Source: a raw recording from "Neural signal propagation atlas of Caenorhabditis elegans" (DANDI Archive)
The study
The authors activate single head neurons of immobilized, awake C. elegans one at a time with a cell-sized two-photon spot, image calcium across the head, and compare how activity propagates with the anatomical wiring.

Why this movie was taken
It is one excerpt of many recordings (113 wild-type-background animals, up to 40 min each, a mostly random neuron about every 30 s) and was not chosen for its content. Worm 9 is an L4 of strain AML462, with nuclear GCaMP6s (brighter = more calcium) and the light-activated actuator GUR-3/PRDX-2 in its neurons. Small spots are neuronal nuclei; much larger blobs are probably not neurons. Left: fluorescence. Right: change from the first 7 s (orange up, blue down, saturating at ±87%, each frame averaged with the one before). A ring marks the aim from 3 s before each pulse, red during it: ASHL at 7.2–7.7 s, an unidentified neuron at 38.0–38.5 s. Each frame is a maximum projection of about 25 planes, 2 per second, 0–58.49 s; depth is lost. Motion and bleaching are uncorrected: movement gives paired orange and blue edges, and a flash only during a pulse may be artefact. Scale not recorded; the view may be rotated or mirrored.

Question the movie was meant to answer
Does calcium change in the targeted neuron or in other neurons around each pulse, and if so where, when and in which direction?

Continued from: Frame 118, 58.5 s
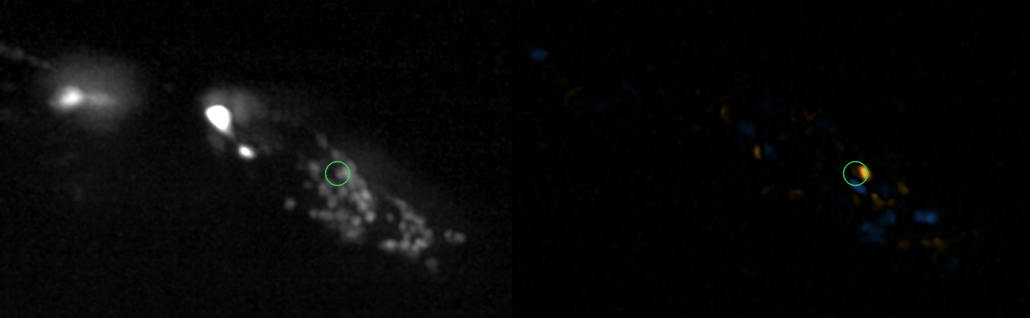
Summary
Head neurons signal through graded voltages, synapses, gap junctions and peptides; nuclear GCaMP6s reports the resulting calcium with a lag. Until 7 s most nuclei were quiet, though two at the far end were already dimming. The half-second flicker of the large cells and the cord reflected alternating sampling depth, not physiology.

After ASHL's pulse (7.2–7.7 s), a nucleus inside the aim rose weakly by 8.0 s, at one sampled depth only. A neighbour at the aim's edge rose strongly from about 12 s, a nucleus toward the presumed nerve ring from 16 s, and a third, beyond it, was clearly raised by 19 s; a fourth, weaker one joined near 21 s. A nucleus on the aim's opposite side lost half its signal from 10 to 17 s. The third weakened at 25 s and recovered by 32 s.

The second began to fade at about 34 s, before the second pulse (38.0–38.5 s). A nucleus at the new aim's edge rose from about 40 s, steepened near 44 s and stayed high to the end. The second and third reached baseline by 44 and 47 s; the first declined slowly from about 30 s.

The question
The movie answers this partly. Calcium changed in particular neurons after each pulse. After ASHL's pulse, one nucleus inside the aim rose by about a third at once (8.0 s, fuller volumes only, seen weakly), and three others rose strongly from about 12 to 19 s, at the aim's edge and toward and beyond the presumed nerve ring (25.5 s shows them). After the second pulse, one nucleus at the aim's edge rose from about 40 s and was strong by 45 s (58.5 s). Falls also occurred: the nucleus across the ASHL aim lost about half its signal from 10 s (31.5 s shows it), and one beside the third cell dimmed later. One far nucleus fell before the first pulse and recovered by 53 s. General bleaching cannot explain these falls; inhibition, spontaneous decline or local refocusing could. Neither the targets' identity nor causation is settled; spontaneous activity fits too.

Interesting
1. Both strong risers sit at the edge of their aim, offset toward the presumed nerve ring. They could be the targets, imaged with a small registration offset and responding slowly, or neighbours. In another worm of this dataset a nucleus centred in the ring for VB2 also brightened over several seconds, so a slow target response is plausible. Confidence: low, with two cases. Test: calibrate the spot, identify the cells by a multicolour atlas, and repeat pulses with sham aims and animals lacking GUR-3/PRDX-2.

2. The first neurons shared a plateau but not its timing: the third weakened at 25 s, recovered by 32 s and fell by 47 s, and the second faded as its immediate neighbour peaked at 36–37 s, before any new pulse. This suggests loosely coupled cells rather than one rigid state. Confidence: moderate for the pattern, low for the mechanism. Test: track nuclei in 3D over long recordings, and silence one cell or disrupt its gap junctions.

3. At the ASHL aim, adjacent nuclei moved in opposite directions, one roughly tripling while another halved, partly recovered and fell again. This could be inhibition or competing network states. Confidence: moderate that calcium fell, low for the cause. Test: look for repeated anticorrelation after correcting motion and bleaching with a calcium-insensitive marker, then block candidate inhibitory transmission.

